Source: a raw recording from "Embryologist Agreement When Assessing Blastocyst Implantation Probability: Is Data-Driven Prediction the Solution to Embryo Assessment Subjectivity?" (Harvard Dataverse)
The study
Recordings of single human IVF embryos were graded for implantation probability by embryologists and by a model, and three embryologists also gave morphology (Gardner) scores. There are no treatment or control groups. The grade and outcome of this embryo are not given.

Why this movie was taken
It is one routine recording of the collection, not chosen for what it shows, and may be uneventful. One living human embryo lies in a round culture microwell of a time-lapse incubator (EmbryoScope-type, inferred). Grey is label-free transmitted light at one focal plane, with no fluorescent marker; the large ring is the wall of the well. 471 frames, about 15.1 min apart (slightly uneven), run from 0.6 to 118.7 h on the instrument's clock (zero inferred to be insemination); frame 100 = 25.3 h, 200 = 50.5 h, 300 = 75.6 h, 400 = 100.8 h. Pixel size is not recorded. No stimulus or treatment is recorded; insemination method and culture conditions are unknown. Later source frames without an embryo were cut. The movie comes from compressed video, shrunk, with corner labels blanked, one fixed contrast and no registration. Abrupt whole-field changes of position, focus or brightness are probably from the instrument or dish handling.

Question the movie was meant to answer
How does this embryo's appearance change over the recording, and when do any changes occur?

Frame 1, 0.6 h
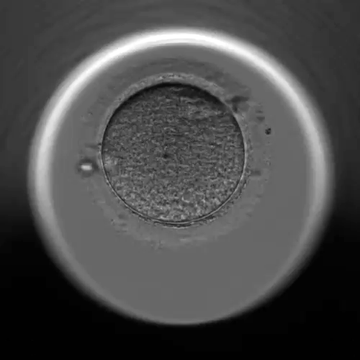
The egg is still a single cell, at the very start of development if the clock's zero is insemination. The ooplasm is evenly granular, packed with organelles and maternal stores of RNA and protein, and a smooth plasma membrane bounds it. It nearly fills the zona pellucida, the glycoprotein coat seen as a paler band around it, so the perivitelline space is very narrow. No pronuclei, cleavage furrow or definite polar body can be made out in this focal plane. That fits an egg less than an hour after insemination, but one frame cannot show that sperm has entered or activated it. The coat is largely free of cumulus cells, which at this hour probably points to sperm injection, though the method is not recorded.

In other human embryos, sperm-triggered calcium oscillations restart meiosis, the second polar body is extruded within a few hours, and two pronuclei form, then disappear before first cleavage at roughly a day. Maternal products drive the early divisions until the embryonic genome takes over around the four- to eight-cell stage. Compaction, then a fluid-filled blastocyst with trophectoderm and inner cell mass, follow by about day five. With no treatment applied, the recording asks which of these steps this embryo completes, and when.

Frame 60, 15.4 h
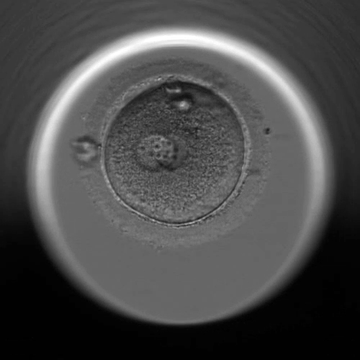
The egg has been activated and is now a zygote with two pronuclei, most likely one maternal and one paternal, as expected after normal fertilisation. A pale patch near the cell margin, vague at first, sharpens by about 3 h into a compact body, and beside it a second rounded body bulges from the margin by 4.4 to 4.9 h. They are probably the first and second polar bodies, the second marking the end of meiosis, though one focal plane cannot show which is which or exclude fragments.

One pronucleus can be made out by about 6.4 h and both by about 7.2 h, already side by side and off-centre. They become more distinct by 10.4 h as nuclear envelopes enclose the decondensing chromatin, and by 15.4 h they overlap in this view. In other zygotes, sperm-centrosome microtubules and dynein bring them together. Their dark spots, nucleolar precursor bodies, become larger and clearer and gather towards the shared border, where chromatin also tends to cluster. DNA replication is probably under way, but cannot be seen here. Both envelopes persist, and no cleavage has begun.

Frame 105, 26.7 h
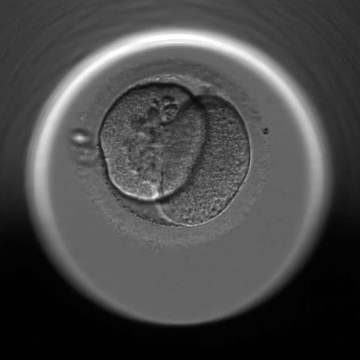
The zygote has completed its first mitosis and is now a two-cell embryo. Through 23.4 h both pronuclei persist; they shift until they lie more side by side, nearer the cell centre, with several nucleolar precursor bodies gathered at their shared border. Elsewhere, such clustering accompanies chromatin polarised towards the partner genome, which probably helps the two parental spindles align.

The slow phase ends abruptly. Between 23.4 and 23.7 h both pronuclei vanish together, leaving uniformly granular cytoplasm, as expected when CDK1–cyclin B dismantles the envelopes at mitotic entry. The cell also pulls slightly away from the zona, probably through rising cortical tension. It stays undivided for about 2.5 h, enough for spindle assembly and chromosome alignment, and between 25.9 and 26.2 h an actomyosin ring has presumably closed the furrow, producing two blastomeres of broadly similar size that overlap in this view. Small bodies and ruffles then gather along the cleft; they may be polar bodies, fragments or membrane blebs from cytokinesis. No daughter nuclei are clear, so whether each cell has a single nucleus remains unknown.

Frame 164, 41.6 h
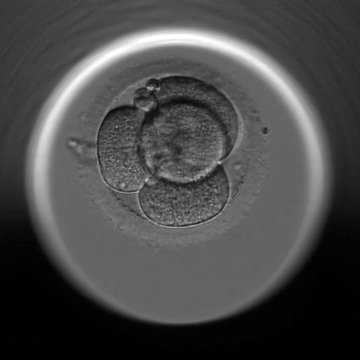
Both blastomeres have completed the second round of cleavage, making a four-cell embryo. The two-cell stage lasts about 11 h, long enough for DNA replication and a G2 phase. The cells round up smoothly by 29.2 h, and most of the small bodies near the cleft are no longer visible. Some were therefore probably cytokinetic blebs that were reabsorbed, though rotation out of focus is possible.

From about 29 h pale round nuclear structure, sometimes looking paired, shows in one blastomere; whether this is one nucleus or two stays unresolved. It is still there at 35.5 h and gone by 35.7 h, as expected when the envelope breaks down for mitosis. The other blastomere cleaves first, at about 37.0 h, giving a brief three-cell stage; the blastomere whose nucleus had vanished follows by 37.5 h, so the two cycles differ by roughly half an hour or less.

One daughter lies over the other three, a roughly tetrahedral packing probably produced by differently oriented spindles. By 41.6 h this cell has become rounder, as probably expected when the cortex settles after cytokinesis. The daughters look broadly similar in size, and little fragmentation is seen: two small bodies at the margin may be polar bodies or fragments.

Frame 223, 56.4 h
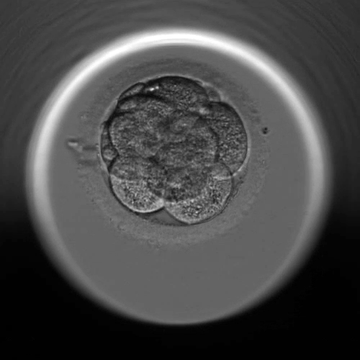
The four blastomeres have gone through a third, nearly synchronous round of cleavage, giving an embryo of about eight cells, though overlap in one focal plane prevents an exact count. The four-cell stage lasts about 12 h, with little outward change through 46.6 h, presumably while DNA is replicated and cells pass through G2. At 48.8 h the overlying cell looks slightly broader with a softer edge, possibly as it prepares to divide. It is nevertheless the last to do so. Cleavage begins in the outer cells at about 49.6 h, passes through them one after another, and reaches the overlying cell at 50.6 to 50.9 h, so all four divide within roughly 1.3 h. The cytoplasm is being partitioned without obvious growth.

From 51.4 to 56.4 h no further division is clear. The overlying cells lose their sharp outlines and sit more closely together, perhaps through early E-cadherin adhesion, although a focus shift could contribute. Outer cells still bulge with clefts between them, so the embryo has not compacted. Small bodies at the margin remain either polar bodies or minor fragments.

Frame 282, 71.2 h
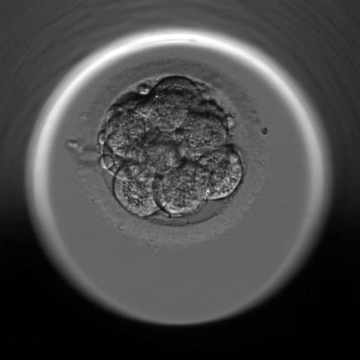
The embryo has gone through most of a fourth round of cleavage and now has more than eight cells, perhaps 12 to 16, though overlap prevents a firm count. The eight-cell stage lasts about 12 h with little outward change through 61.4 h, when the major wave of embryonic genome activation is expected from other human embryos; transcription cannot be seen here.

The divisions then come singly or in small groups, spread over about 6 h, so this round is much less synchronous than the earlier ones. Smaller cells appear on one side by 63.7 h, a large outer cell is cut in two by a furrow between 65.2 and 65.4 h, another splits at about 67.6 h, and more small rounded cells appear on the opposite flank at 68.9 to 69.5 h. Each time, neighbouring cells are pushed aside and regain sharp, rounded outlines. The close packing seen earlier therefore loosens: any early adhesion was probably weak and overcome as cells rounded for mitosis.

By 71.2 h the cell mass has drawn away from parts of the zona, but its deep clefts show that it has not compacted. More small bodies lie at the margin, probably fragments or blebs shed around division.

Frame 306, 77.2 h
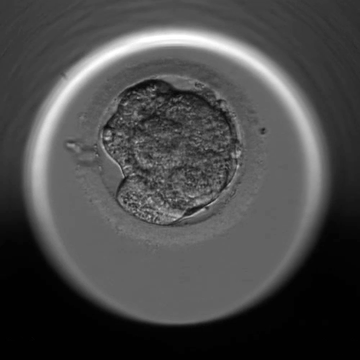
The embryo is compacting into a morula. The blastomeres flatten against one another, starting on one side: between 71.2 and 73.2 h the clefts there fill in and the bulging cells merge into a smooth, taut outline. By 74.2 h most cells form one rounded mass in which individual borders can hardly be traced. A few cells at the opposite side lag, staying rounded and sharply bordered through 76.2 h; by 77.2 h they too spread onto the mass, though a deep notch between them shows that compaction is incomplete.

In other human embryos, actomyosin tension rises at the outer cell surfaces while E-cadherin contacts hold, so contacts widen as the exposed surface shrinks. That probably operates here, and the mass draws further from the zona in places. The lagging cells may have weaker contractility or have divided later; neither can be seen. Small bodies remain outside the mass, so probably fragments left out of compaction. Cells can no longer be counted, and no cavity is visible.

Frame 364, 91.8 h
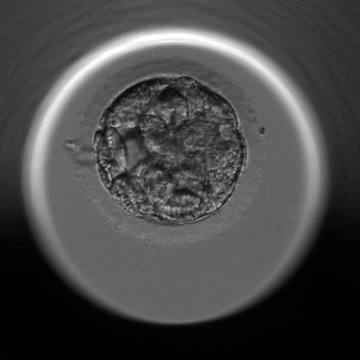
The morula has begun to cavitate and is becoming an early blastocyst. Compaction first peaks: by 79.8 h the lagging cells join one smooth mass, leaving small bodies outside. It then partly reverses, and at 82.0 to 84.5 h rounded cells bulge from the surface, probably as cells lose tension or round for a fifth division, though no single division can be followed. By 87.0 h most of the mass is smooth again, with a few lobes left on one side.

Curved internal borders appear by 89.3 h, and by 91.8 h clear pockets separate the cells, the most obvious beneath a thin outer cell. The embryo swells to fill the zona, closing the perivitelline space. In other mammalian embryos, outer cells seal with tight junctions and pump sodium inward, water follows, and pressure opens small lumens that later merge; several pockets here fit that. Inner cell mass and trophectoderm cannot yet be told apart.

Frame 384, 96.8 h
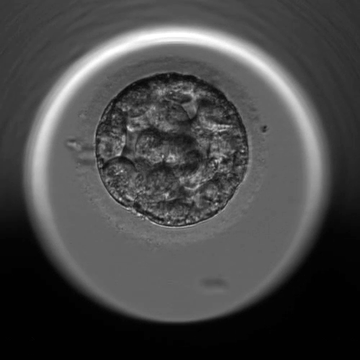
The embryo is still an early blastocyst, and its cavity is forming as several unstable pockets that have not yet become one blastocoel. The pocket beneath the thin outer cell widens until about 93.8 h, then narrows as others open elsewhere; by 95.1 h the largest lies between cells on another side, with smaller gaps around a central cell cluster.

The young cavity then deflates in two abrupt steps. The embryo loses about 2 to 3% of its diameter between 94.1 and 94.3 h, partly recovers, then loses about 6% between 95.1 and 95.6 h, roughly a sixth of its volume if spherical. The pockets shrink with it, and it has largely re-expanded by 96.8 h, with only narrow gaps open. Losses this quick suggest leakage through immature tight junctions, perhaps as cells round to divide, rather than slowed pumping.

In mouse embryos, pumped fluid fractures cell contacts into many small lumens, which exchange fluid and coarsen into a single cavity [PMC8445475]. Fluid may also be redistributing that way here, though cell movement through the single focal plane could hide pockets. The central cluster may include future inner cell mass, but its fate cannot be read, and no thin, continuous trophectoderm is evident.

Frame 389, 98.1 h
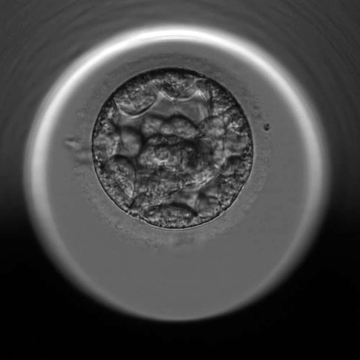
The embryo is joining its separate pockets into a larger cavity, the clearest step yet towards a single blastocoel. From 96.8 to 97.6 h a small angular pocket between outer cells and the central cluster widens steadily, and a second opens beside it. At 97.8 h only a narrow bridge separates them; by 98.1 h it has gone and one lumen arches over the cluster. Its loss probably means that fluid pressure pulled apart a last cell contact, though the bridge could have left the focal plane. Smaller spaces also open on other sides of the cluster.

The embryo's diameter grows by about 5%, so fluid is probably being gained as well as redistributed, which fits sodium-driven water entry and a better-sealed outer layer. The earlier shrinkage was therefore temporary. Outer cells now line the zona but still bulge thickly into the cavity, so trophectoderm is not yet stretched thin. The central cells stay together, possibly including future inner cell mass.

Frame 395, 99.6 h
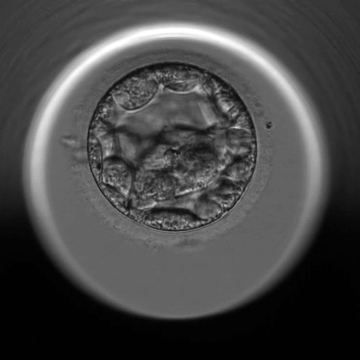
The embryo is now expanding around one dominant cavity, a young blastocoel, rather than shuffling fluid between pockets. Its diameter rises steadily by about 4 to 5% in 1.5 h, roughly 14% in volume if it is spherical, with no collapse. That favours net water entry behind a better-sealed outer layer, probably still driven by sodium pumping.

The lumen deepens as the central cells retreat from it. Between 98.1 and 98.8 h it spreads round one flank of the cluster, and by 99.6 h the lobes that bulged into it have flattened or left the focal plane. Faint strands cross it from 98.6 to 99.4 h and are lost by 99.6 h; they may be stretched cell contacts or borders of out-of-focus cells.

One outer cell flattens into a thin lens, as expected of stretching trophectoderm, while its neighbour stays thick and rounded, so thinning is uneven. The cluster lies increasingly opposite the lumen, where an inner cell mass could form, but smaller spaces behind it keep its identity uncertain.

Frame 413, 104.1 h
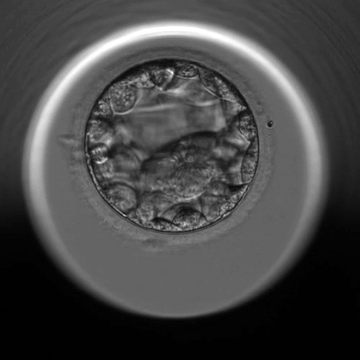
The blastocyst undergoes a partial collapse and then recovers. It expands until 100.6 h, then loses about 10% of its diameter by 101.6 h, a little over a quarter of its volume if spherical. About half of that loss comes in the first 15 minutes, and the blastocoel becomes shallower. By 104.1 h it has regained its earlier size and again presses against the zona. The outer layer therefore probably leaked fluid briefly, then resealed while ion pumping continued; whole-layer contraction could also have helped expel fluid.

The collapse begins just as a large rounded outer cell on one flank gives way, at 100.6 to 100.8 h, to smaller adjoining cells, which suggests a division. During recovery, another large rounded outer cell is replaced by a smaller one with neighbours beside it, and the broad domed cell on the opposite side by two lobes. Each change could be division, although cells may have shifted focus. In mouse blastocysts, mitotic rounding can loosen tight junctions under pressure, and the timing of the first change makes that a plausible trigger here.

The central cluster remains together opposite the restored cavity, strengthening its case as future inner cell mass. Trophectoderm is still unevenly thick.

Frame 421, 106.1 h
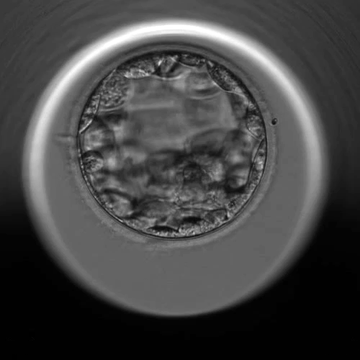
The blastocyst is now expanding past its earlier maximum and has begun to stretch its coat. Its diameter grows steadily by about 8% in 2 h, roughly a quarter more volume if spherical, with no new collapse, and the zona around it thins visibly. The outer layer has therefore probably resealed well enough for pumped sodium and the water that follows it to build pressure against the zona.

Trophectoderm cells are being drawn out along the wall: the rounded outer cell broadens and loses its bulge by 105.9 to 106.1 h, while some neighbours remain thick. From 104.9 h a fine thread rises from the central cluster; at 105.1 to 105.4 h it spans the blastocoel to the opposite outer cells, and by 105.9 h it is gone. It may be a stretched cell contact or a cytoplasmic string, as described in other human blastocysts, that broke, retracted or left focus.

The cluster loses its crisp domed border and looks flatter, perhaps partly through a focus change, so a compact inner cell mass is not yet clear.

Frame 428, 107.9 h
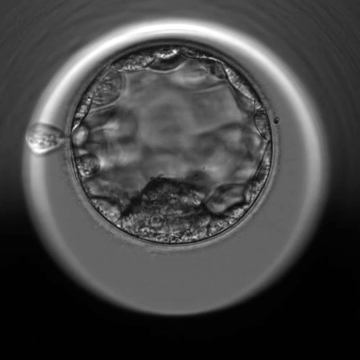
The blastocyst is herniating through a narrow opening in the zona, the first sign of hatching. A faint streak, present there since the start of the recording, crosses the coat at 106.1 h. Nothing protrudes at 106.6 h, but a bulb on a thin neck stands outside at that spot by 106.9 h and keeps growing to 107.9 h, when it is granular, so it is probably a trophectoderm process squeezed outward by blastocoel pressure. So sudden an exit through so narrow a neck suggests a small pre-existing hole, perhaps an injection track, rather than general zona dissolution; neither can be confirmed.

The embryo's diameter still grows by about 6%, roughly a fifth more volume if spherical, so the breach is not causing a collapse and the outer layer probably remains sealed there.

The loose cluster becomes a compact, sharply bordered dome between 106.6 and 107.1 h, then flattens slightly. This is now a convincing inner cell mass, so its earlier flattened look was probably temporary or focus-related. Cell adhesion could tighten it, but rotation or refocusing could also explain so quick a change.

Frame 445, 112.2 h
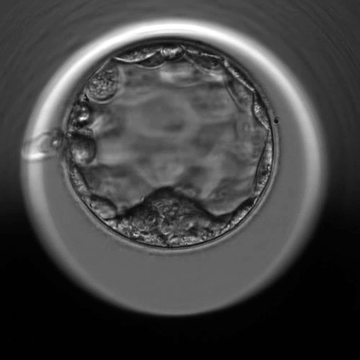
Hatching stalls while the blastocyst keeps expanding slowly. The process outside the zona stays dynamic but does not widen into a true hatching front. It is granular until 108.6 h; from 108.9 h a second body, a clear, organelle-poor bleb by 109.4 h, stands beside it, gone by 110.2 h. This suggests pressure lifting membrane off its actin cortex, followed by retraction. At 111.2 h the granular process becomes lobed, and from 111.4 h it is paler and elongated, while a rounded cell just inside the neck has enlarged since 110.2 h. Cytoplasm may be drawing back through the hole, though rotation or defocus could also explain this.

As the bleb forms, the embryo deflates slightly, losing about 3% of its diameter between 108.7 and 109.4 h, roughly a tenth of its volume if spherical. It then recovers and ends about 5% larger than at 107.9 h, much slower growth than before, so pumping probably now only modestly outpaces leakage and zona resistance. The trophectoderm thins beside the inner cell mass, where a bulging cell flattens by 111.4 h, and polygonal cell outlines show across the cavity. One thick outer cell instead rounds up by 112.2 h, possibly for mitosis. The inner cell mass remains a coherent dome with tapering flanks, supporting its identity.

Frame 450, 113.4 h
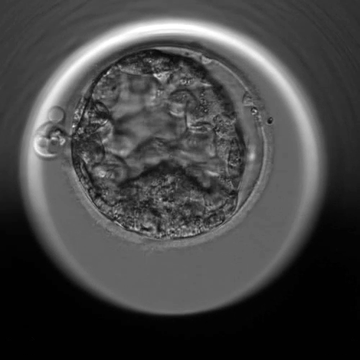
The blastocyst collapses abruptly, within one 15-minute interval. It holds its full size through 113.2 h, then by 113.4 h loses about 14% of its mean diameter, very roughly a third or more of its volume. That is too fast for slowed pumping alone, so a junction probably opened and pressure drove blastocoel fluid out, perhaps helped by contraction of the outer layer. Trophectoderm cells, no longer stretched, become thick and granular. The zona recoils inward and looks thicker, showing its stretch was partly elastic.

The embryo pulls away from the zona opposite the hernia, leaving small bodies behind, but stays against the neck, probably tethered there. Before the collapse, the rounded cell inside the neck enlarges and the outside process breaks up into clear blebs. The leak may have begun there, so the seal I inferred earlier at the breach is now doubtful, but the site is not visible.

A small round body appears on the inner cell mass from 112.9 h, perhaps a bleb or shed cell. The mass remains coherent, and a reduced cavity persists.

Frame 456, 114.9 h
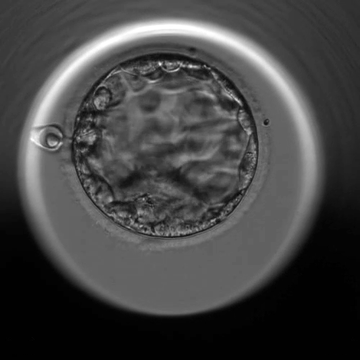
The blastocyst re-forms its cavity quickly, but it remains well below its pre-collapse size. The embryo first shrinks slightly further until about 113.9 h, then grows by about 6% in diameter, rounding up and refilling the zona by 114.4 h. Much of that gap closes because the zona keeps recoiling around it, by about another 4% in width between 113.4 and 114.4 h, which points to a slow, viscous part of its stretch as well as the elastic one. By 114.9 h renewed swelling holds the embryo against the coat.

Trophectoderm cells spread from thick, granular blocks into lenses joined by thin edges, as fluid pressure probably returns behind resealed junctions, with sodium pumping intact. The breach is therefore not a large lasting leak, though slow leakage is possible.

The inner cell mass becomes lower and less sharply domed, perhaps drawn out by the stretching wall, or partly out of focus. Outside, a separate bleb is lost by 114.4 h and the hernia becomes more compact but stays necked, so hatching has not advanced.

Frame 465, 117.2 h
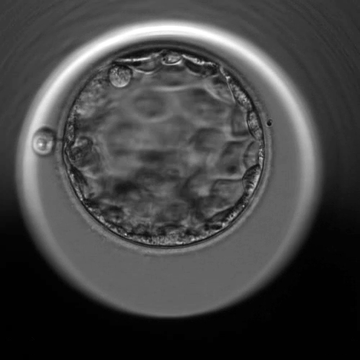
The blastocyst re-expands, interrupted by a brief contraction. It grows until 115.9 h, loses about 5% of its diameter within the next 15 minutes, then swells without pause from 116.2 to 117.2 h. Overall it gains about 8%, roughly a quarter more volume if spherical, and the zona thins again. Pumping therefore outpaces leakage, and the small deflation was probably a transient junctional leak that resealed.

Trophectoderm cells flatten unevenly, and their polygonal outlines show across the cavity. Just before the contraction, small rounded bodies stand out on the wall, possibly dividing cells that loosened junctions. A neighbouring lens-shaped cell rounds from 116.4 h into a granular sphere bulging into the cavity by 117.2 h, probably entering mitosis, though extrusion is possible.

The inner cell mass no longer forms a distinct dome; it may be flattened or out of focus. The hernia extends a tail at 115.7 h, then retracts to a round bulb on a thin neck, so hatching still has not advanced.

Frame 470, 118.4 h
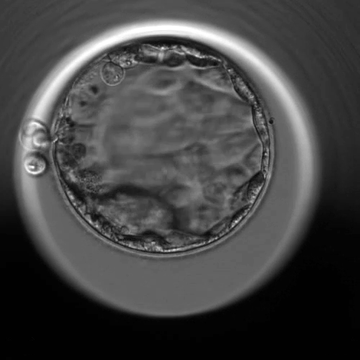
The blastocyst keeps inflating, and its pressure now pushes more material through the old breach. Its diameter grows steadily by about 7%, nearly a quarter more volume if spherical, with no collapse, and the zona thins further, so sodium-driven water entry probably still exceeds leakage.

The bulb outside is displaced along the coat from 117.9 h. By 118.2 h a second body lies beside it at the neck, and by 118.4 h this is a large, clear, lobed bleb, probably organelle-poor cytoplasm under thin membrane. The older bulb may have pinched off. The neck stays narrow, so this is renewed herniation, not yet effective hatching.

The rounded trophectoderm cell remains round and becomes less granular, without visibly dividing. Two hours of rounding weakens my mitosis reading; arrest or extrusion is possible. Beside it, two compact dark bodies emerge by 118.2 h and sharpen by 118.4 h in a pale, flat stretch of the wall. They may be condensed chromosomes, which would mean mitosis nearby, but dying nuclei or prominent nucleoli would look similar.

A sharply bordered mound reappears where the inner cell mass lay, so its earlier loss was probably rotation or focus rather than dispersal.

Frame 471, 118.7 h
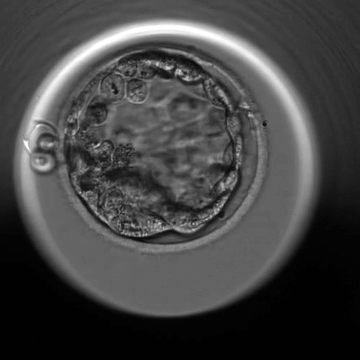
The blastocyst collapses again as the recording ends, within about 15 minutes. Its mean diameter falls by roughly 13%, very roughly a third of its volume if spherical, too fast for slowed pumping alone. A junction probably opened under pressure, with contraction perhaps helping to expel fluid. The embryo pulls away from the zona mainly opposite the hernia, while the coat recoils and thickens. A large cavity remains, and trophectoderm cells thicken as tension is released.

Two large rounded cells now stand side by side on the wall near the earlier sphere. One contains a dark central bar resembling condensed chromosomes on a metaphase plate, so mitosis again becomes plausible and could have loosened junctions; arrest or a dying nucleus remains possible without a DNA label.

Near the inner cell mass, granular cells crowd together and its border is unclear. The outside bleb becomes angular, perhaps losing pressure, but hatching has not advanced. Recovery from this collapse cannot be judged.

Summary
This embryo runs from egg to blastocyst, first by partitioning egg cytoplasm, then by adhesion and fluid pressure. Two pronuclei appear by about 7 h and vanish between 23.4 and 23.7 h. Two cells are present by 26.2 h, four by 37.5 h after a brief three-cell stage, and about eight by 50.9 h, through nearly synchronous divisions without obvious growth. The next round, from about 63.7 to 69.5 h, is much less synchronous. Blastomeres compact from about 72 h to 79.8 h, partly loosen until about 84.5 h, and open fluid pockets by 89.3 to 91.8 h. By 98.1 h pockets join, and one cavity dominates by 99.6 h. Sodium pumping behind tight junctions, known from other mammalian embryos, probably drives this. Expansion stretches the trophectoderm and zona, and a convincing inner cell mass stands out by 107.1 h. The blastocyst herniates through the zona by 106.9 h but has not hatched when the recording ends. Inflation is interrupted by deflations: small ones at 94.1 to 95.6, 108.7 to 109.4 and 115.9 to 116.2 h, and larger ones at 100.6 to 101.6, 113.2 to 113.4 and 118.4 to 118.7 h. All but the last, where the recording ends, are followed by re-expansion.

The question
The movie answers this clearly for the main stages and partly for finer events. The egg is a single granular cell at 0.6 h, a cluster of rounded, uncompacted cells at 71.2 h, a young blastocyst at 99.6 h, and an expanded, herniating one with a domed inner cell mass at 112.2 h. At 118.7 h it has collapsed away from its zona but keeps a large cavity. The frames between place pronuclear loss at 23.4 to 23.7 h, first cleavage at 25.9 to 26.2 h, compaction at about 72 to 79.8 h, and cavitation at 89.3 to 91.8 h. One focal plane leaves late cell counts, the number of nuclei per early blastomere and inner cell mass quality uncertain. In pooled human studies, spontaneous collapse goes with fewer euploid embryos and pregnancies (PMC10546075), but that cannot be read for one embryo. Grade, implantation potential and recovery from the last collapse cannot be judged.

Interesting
First, a streak already crosses the coat at 0.6 h and persists to 106.1 h, and the hernia emerges within a few degrees of it. The coat hardly rotates, because a particle on its far side keeps its bearing. The site lies roughly 110° from the polar bodies, not far from the right angle at which sperm are usually injected. An injection track could have marked the future breach. My confidence is moderate, because the small body outside the coat there drifts and adhering cumulus material could mislead. Injection records and focal stacks, compared with conventionally inseminated embryos, would test it.

Second, rounded trophectoderm cells accompany several collapses. One gives way to smaller cells just as the 100.6 h collapse begins, and one at 118.7 h holds a metaphase-like bar. Mitosis may weaken junctions under pressure. Leakage at the hernia could also cause the later collapses, but not those before it emerged. Confidence is low to moderate. Donated research embryos with live DNA and junction labels, plus a fluid-phase dye, could show timing and leak site.

Third, the zona recoils abruptly at 113.4 h, by about 9% in width, and then slowly, by about 4% more, until about 114.4 h, suggesting viscoelasticity that may affect hatching. Confidence in the recoil is high, in its mechanics moderate. Micropipette aspiration of empty zonae, with and without a hole, could measure it.

